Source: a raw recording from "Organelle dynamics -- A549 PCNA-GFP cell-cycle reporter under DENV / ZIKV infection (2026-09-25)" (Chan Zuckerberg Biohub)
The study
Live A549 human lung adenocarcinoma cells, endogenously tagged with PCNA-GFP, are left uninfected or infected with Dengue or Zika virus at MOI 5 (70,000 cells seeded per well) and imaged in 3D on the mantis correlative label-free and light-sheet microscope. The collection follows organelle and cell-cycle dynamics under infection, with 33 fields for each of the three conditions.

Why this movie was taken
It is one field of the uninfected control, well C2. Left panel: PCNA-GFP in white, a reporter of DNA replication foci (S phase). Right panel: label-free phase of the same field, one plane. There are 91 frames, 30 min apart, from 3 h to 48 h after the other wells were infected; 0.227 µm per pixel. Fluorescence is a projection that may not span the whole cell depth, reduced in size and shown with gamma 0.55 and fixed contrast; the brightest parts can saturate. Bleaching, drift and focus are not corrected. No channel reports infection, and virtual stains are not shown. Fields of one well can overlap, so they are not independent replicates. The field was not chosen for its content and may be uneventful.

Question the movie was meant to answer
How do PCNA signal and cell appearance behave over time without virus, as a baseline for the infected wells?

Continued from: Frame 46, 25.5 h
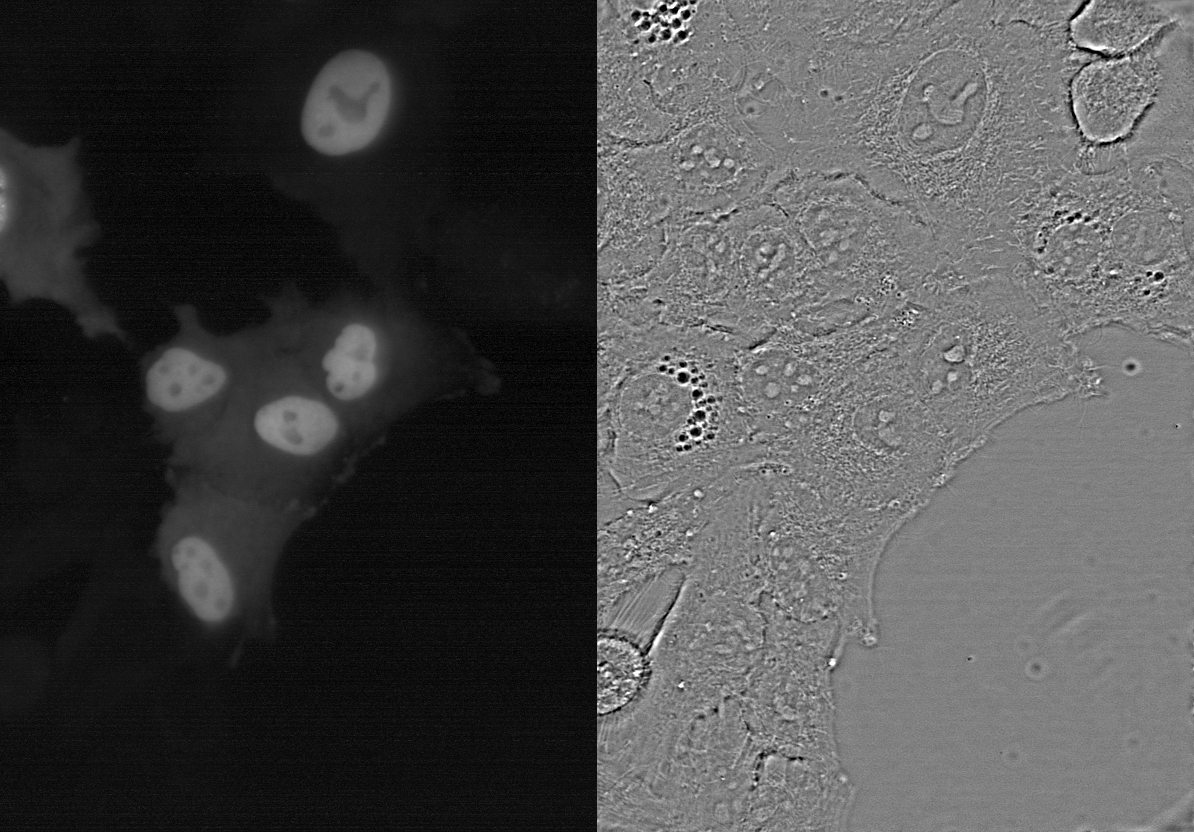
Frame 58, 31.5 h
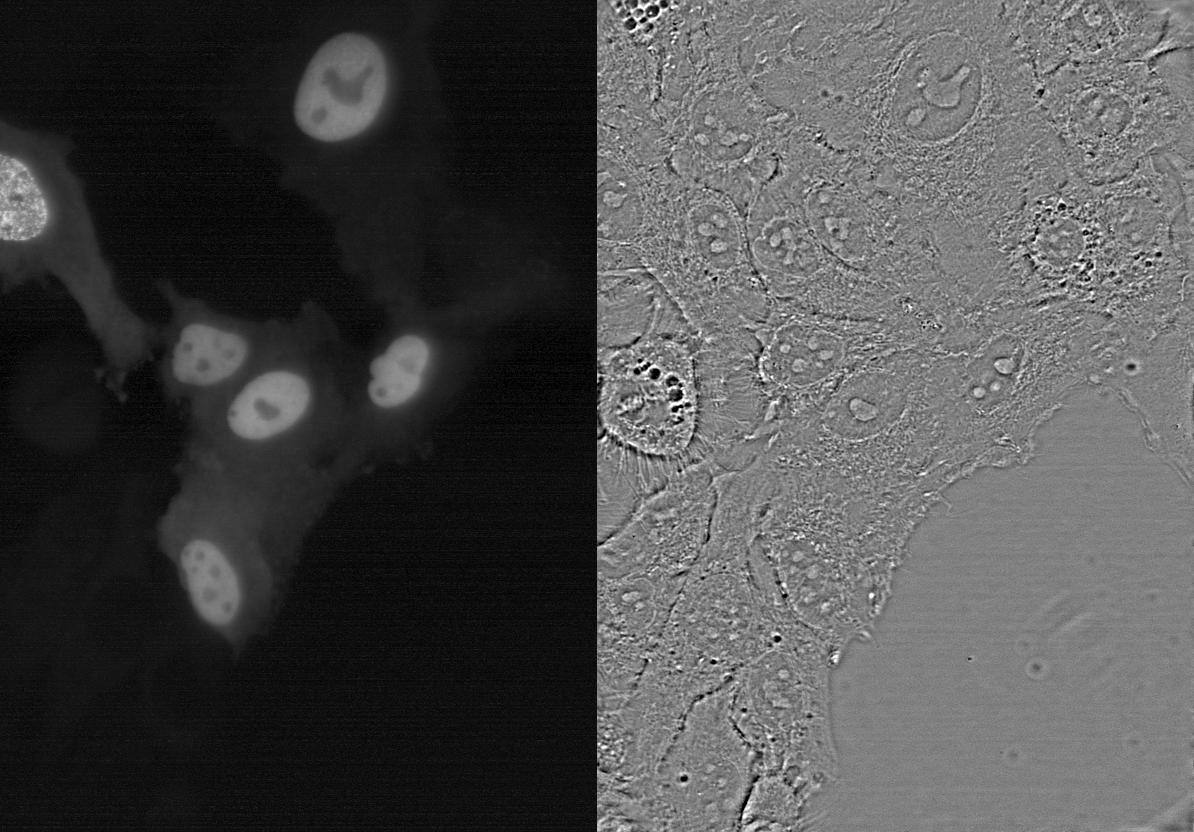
A fifth tagged cell replicates its DNA while the four known daughters stay in G1. As the cell at the field border comes further into view, its nucleus is clearly filled with dense, fine PCNA foci around a dark nucleolus through 31.5 h, confirming S phase, probably early to mid. It keeps migrating meanwhile, extending a long protrusion that reaches the older daughter by about 29.5-30.5 h, then ruffles and draws back slightly.

The daughters remain focus-free about 17.5 and 13.5 h after division. The rounder younger nucleus turns and its separate nucleolar regions merge into one main region, probably by fusion; its lobed sister moves away along the margin.

A dim cell carrying a cluster of large vesicles enters mitosis: it is still spread at 31 h, and by 31.5 h it has rounded on radial retraction fibres, its faint PCNA is diffuse, and a bar crosses its middle beside the vesicles, probably the metaphase plate. The rounded pair respreads by 26.5 h as two nucleated cells, supporting division. The large smooth nucleus still forms no foci after 28.5 h, which fits a long G1 as well as arrest.

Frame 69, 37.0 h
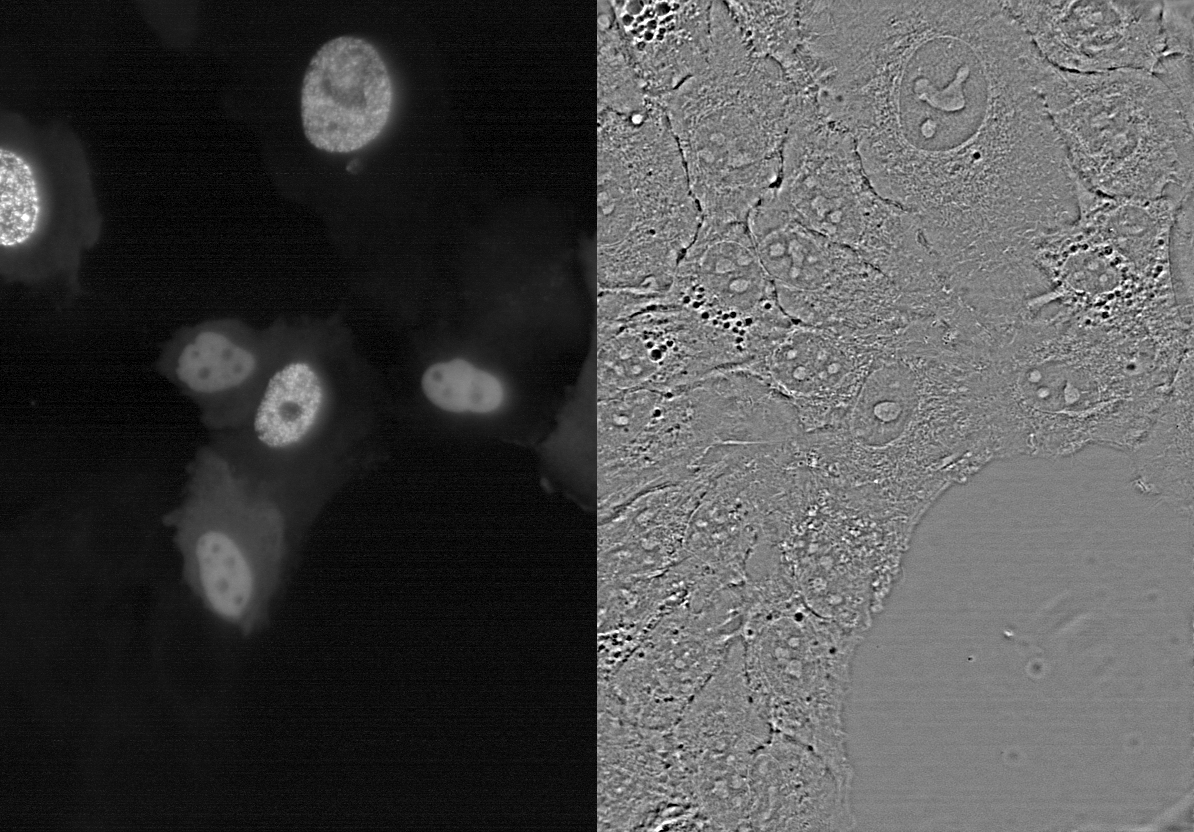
The large, persistently smooth nucleus enters S phase. PCNA is even at 31.5 h but forms discrete foci throughout the nucleus by 32 h, which become finer and denser through 37 h as clamps load at many forks, while the nucleus enlarges from about 350 to 400 µm². Having passed 28.5 h without dividing, the cell was either in a very long G1 or is now re-replicating from a G2-like, probably polyploid state; its size suits the latter, but DNA content is unmeasured. A small PCNA-positive body beside it could be a micronucleus or bleb.

The rounder younger daughter also starts replicating, between 34 and 34.5 h, so its G1 lasted about 16.5 h. Its sister stays smooth, showing that sisters inheriting the same division can commit at different times. The older daughters remain focus-free after about 23 h.

The S-phase cell at the field border withdraws its protrusion while its foci brighten and coarsen. The vesicle-laden mitotic cell divides: by 32 h its vesicles lie in two groups, and by 33 h each group sits beside its own nucleus, so the organelles were shared between the daughters. Another dim cell in the lower sheet retracts at 33 h and is two-lobed and blebbing at 33.5 h, probably also dividing.

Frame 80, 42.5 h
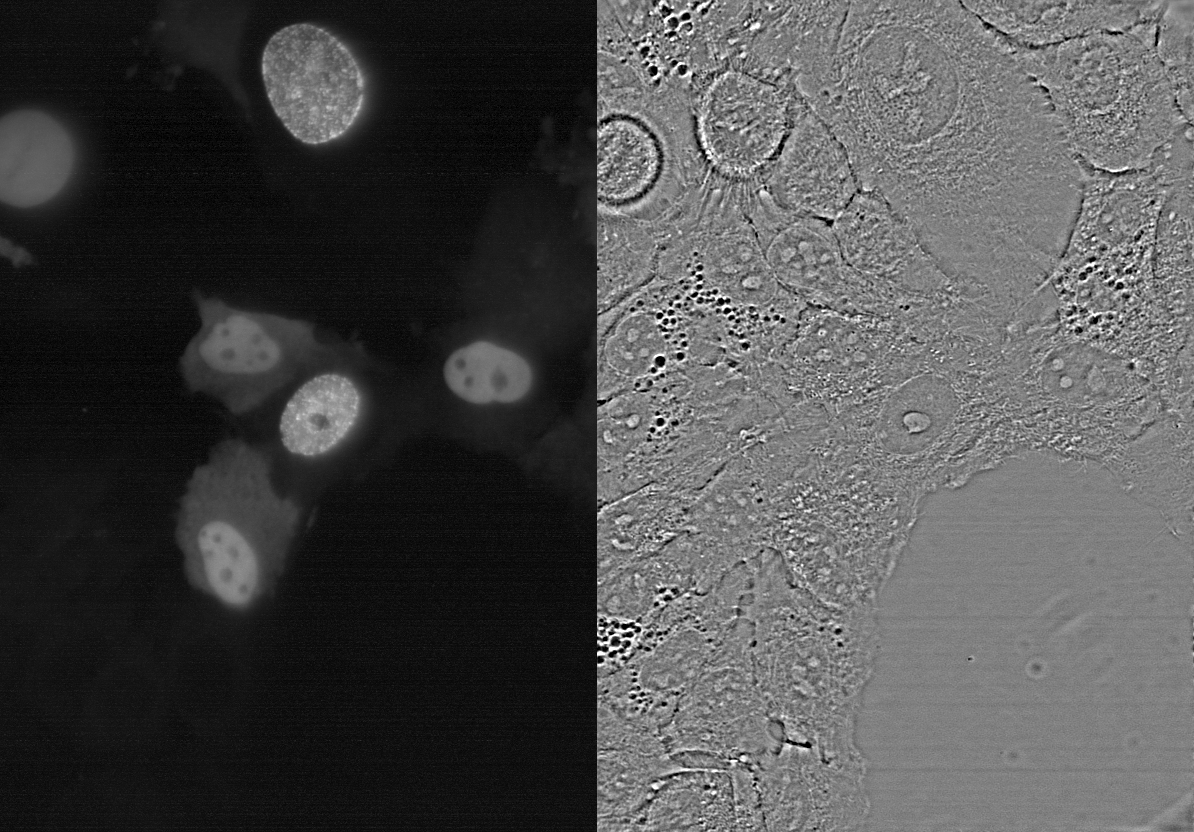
The S-phase cell at the field border finishes replication and enters mitosis. Its foci merge into large, bright late-S clusters by 39 h. By 40 h only a few specks remain in a smooth nucleus, so nearly all clamps have unloaded and G2 has begun. The nucleus is still closed at 41.5 h; by 42 h PCNA fills the whole cell, and by 42.5 h the cell is round, so the envelope broke down after only about 2 h of G2, no longer than in the first cell. A PCNA-containing remnant stays on the substrate it left. Dim neighbours join it: one rounds at 42 h, another on radial fibres at 42.5 h with a plate-like bar, and a third, in the lower sheet, splits into two between 40 and 40.5 h, then respreads.

The very large nucleus, now about 10.5 h into S phase, gains sharper foci, including along its rim, fitting mid S. The younger replicating daughter is still in S phase after about 8 h. Its sister and the older pair stay focus-free, the latter some 28 h after division. The older two are diverging, since nuclear PCNA has fallen by about 30% since 21 h in the upper one but risen by about 20% in the lower. PCNA falls as cells become quiescent in other lines (PMC5464964), so the upper one may be leaving the cycle.

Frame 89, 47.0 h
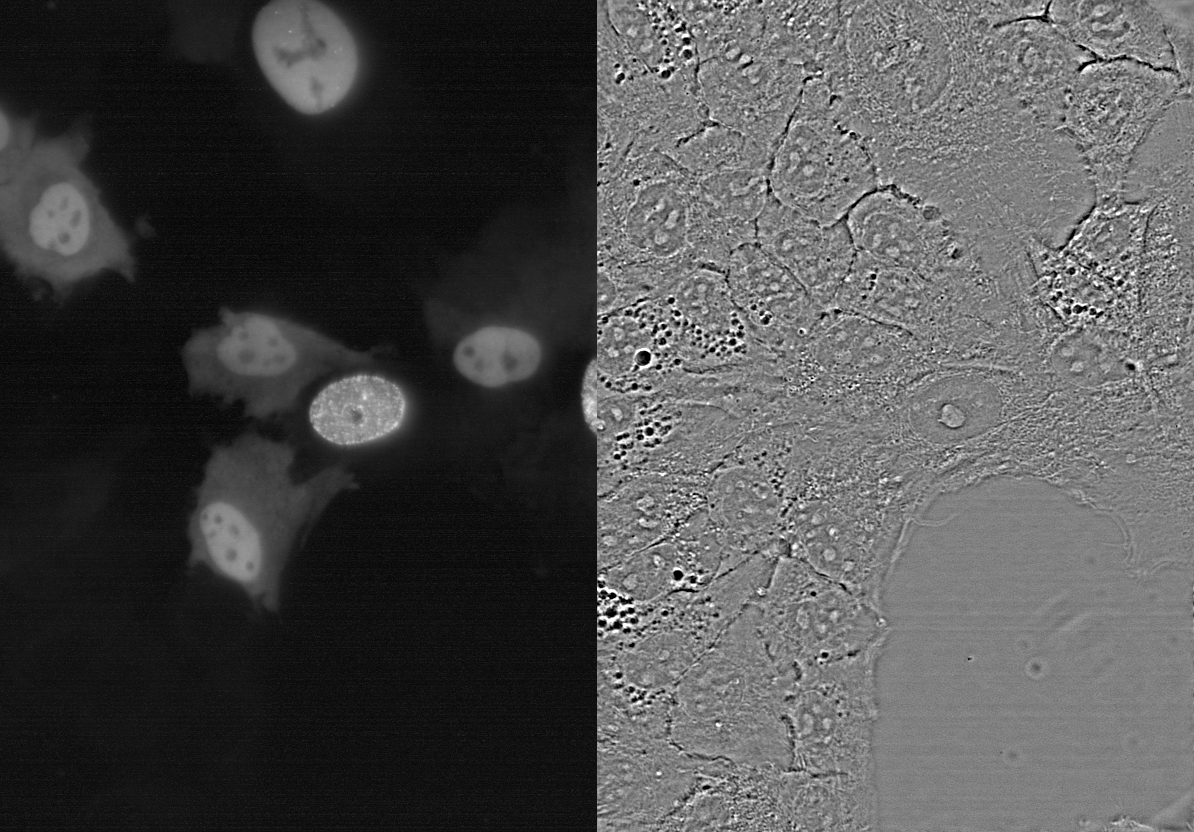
The very large nucleus completes its S phase and enters, or is about to enter, G2. Its PCNA foci coarsen from about 45 h into sparse, bright late-S clusters at 46 h. By 46.5 h most are gone, and by 47 h they have given way to a smooth nuclear pool around branched nucleoli, with only faint specks left, so nearly all clamps have unloaded. Replication took roughly 15 h and followed the usual order, so a huge nucleus did not prevent an orderly programme; whether it was re-replicating remains unknown.

The tagged mitotic cell at the field border divides. By 43 h it is blebbing and cleft into two lobes, and by 43.5 h two nuclei have re-formed, one cut off by the border; they then regain PCNA over the cytoplasm as import resumes in G1. Dim cells divide throughout: one in the lower sheet rounds at 43.5 h and is two flat cells by 44-44.5 h, one near the upper edge is a rounded pair at 45 h, and one in mid-sheet shows two chromosome masses at 45.5 h and two cells by 46-46.5 h.

The younger replicating daughter remains in S after about 12.5 h, with fine internal and rim foci; its sister and the older pair stay focus-free. Lamellae creep onto bare substrate.

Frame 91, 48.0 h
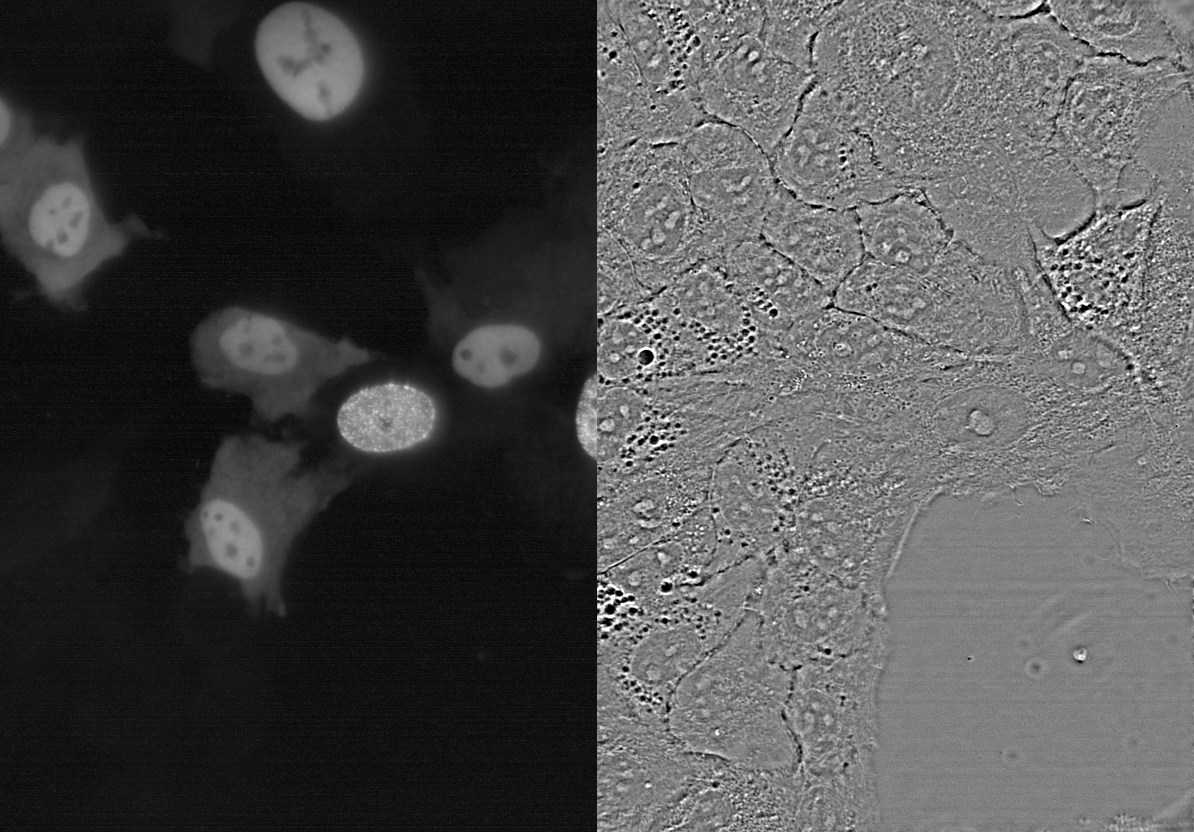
The very large nucleus completes its exit from S phase: the faint specks left at 47 h are gone by 48 h, leaving PCNA smooth around branched nucleoli, so the last visible clamps have unloaded. The cell is now in G2, and the movie ends before showing whether it can divide.

The younger replicating daughter is still in S phase after about 14 h, with foci throughout its nucleus and along the rim but no large late clusters, which fits mid S. A nucleus cut off at the field border beyond its sister is filled with foci, so that cell is replicating too. The sister and older pair remain focus-free about 30 and 34 h after division, in prolonged G1 or quiescence. The newest daughter in full view also lacks foci, as expected for early G1.

Lamellae creep further over bare substrate, and I see no clear death. After 45 h of imaging, these uninfected cells still replicate and migrate, but their G1 and S durations vary widely.

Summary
PCNA marks replication because it clamps polymerases to DNA: it gathers into foci during S phase, becomes diffuse in G2 and fills the whole cell once the nuclear envelope breaks down at mitosis. Two neighbouring cells already in S phase at 3 h passed through coarse late foci, lost nearly all of them by 10.5 and 12.5 h, and the last specks by about 11.5 and 13.5 h. They divided at about 14 and 18 h, after G2 phases of roughly 2 and 3.5 h from the last specks. Their daughters re-imported PCNA and respread. One began S phase about 16.5 h after division and was still replicating at 48 h; the other three never formed foci. A tagged cell at the field border, inside the sheet, finished S phase by about 40 h and divided by 43.5 h. A very large nucleus, smooth until 31.5 h, replicated over about 15 h and cleared its foci by 48 h. At least ten dim cells also divided, while the sheet spread onto bare substrate.

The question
The movie answers this partly. It gives a clear qualitative baseline: foci coarsen, clear before G2 and disperse at mitosis (3-18 h; 37-43.5 h), while large S and G1 variation persists to 48 h. Phase shows that uninfected cells also round, bleb, leave retraction fibres and respread, nearly always because they are dividing. Some carry many vesicles from 3 h, one such cell divides normally and shares them between its daughters (31.5-33 h), and vesicle clusters are prominent at 48 h here and in two other control fields of this well, so none of these features alone indicates infection. I saw no clear death. In one dengue field viewed for comparison, tagged cells with and without replication foci collapse into shrunken, ballooning remains and do not respread; a single field cannot show that the virus is the cause. Only a handful of tagged cells were followed and many were too dim to stage. Brightness also changes with a nucleus's position, falling toward the upper border of the field, so the movie cannot set population rates or an absolute brightness baseline.

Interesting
1. The very large nucleus stayed smooth for 28.5 h, then replicated in normal order. It covered about twice the area of known G1 nuclei before S phase. It may be a polyploid cell re-replicating without division, or a large cell leaving a long G1. S phase is certain; ploidy is a guess. DNA quantification, FUCCI and longer imaging would test this.

2. Sister cells diverged: one entered S phase about 16.5 h after division, the other not within 30 h, and the older pair not within 34 h. In another control field of the same well, two sisters started S phase only about 8.5 and 9.5 h after their division and both began or completed another mitosis about 26 h after it, so the cells here lie toward the slow end. In growing A549 cultures about a fifth of cells lower CDK2 activity after mitosis, in a p21-dependent way (PMC11876327), and in non-transformed cells one sister can arrest while the other cycles (PMC5364389). Inherited damage with p21, crowding or light stress could therefore hold cells in G1. The divergence is clear, its cause unknown. A CDK2 sensor, p21 and 53BP1 staining, and reduced light dose would help.

3. Cytoplasmic PCNA is obvious in new and older daughters but weak in others, and this does not follow S phase. The focus-free younger sister has as little relative to its nucleus as replicating cells (nucleus roughly 15 times cytoplasm at 34 h), and so did the very large nucleus before S, whereas the older pair stays near 3-5 times. Cell spreading and thickness are therefore as likely a cause as cell-cycle state. Between the older two, nuclear PCNA fell by about 30% in one and rose in the other, which may mark the first as quiescent. Confidence is moderate to low. Volumetric nuclear-to-cytoplasmic ratios and Ki67 or phospho-Rb staining would test it.

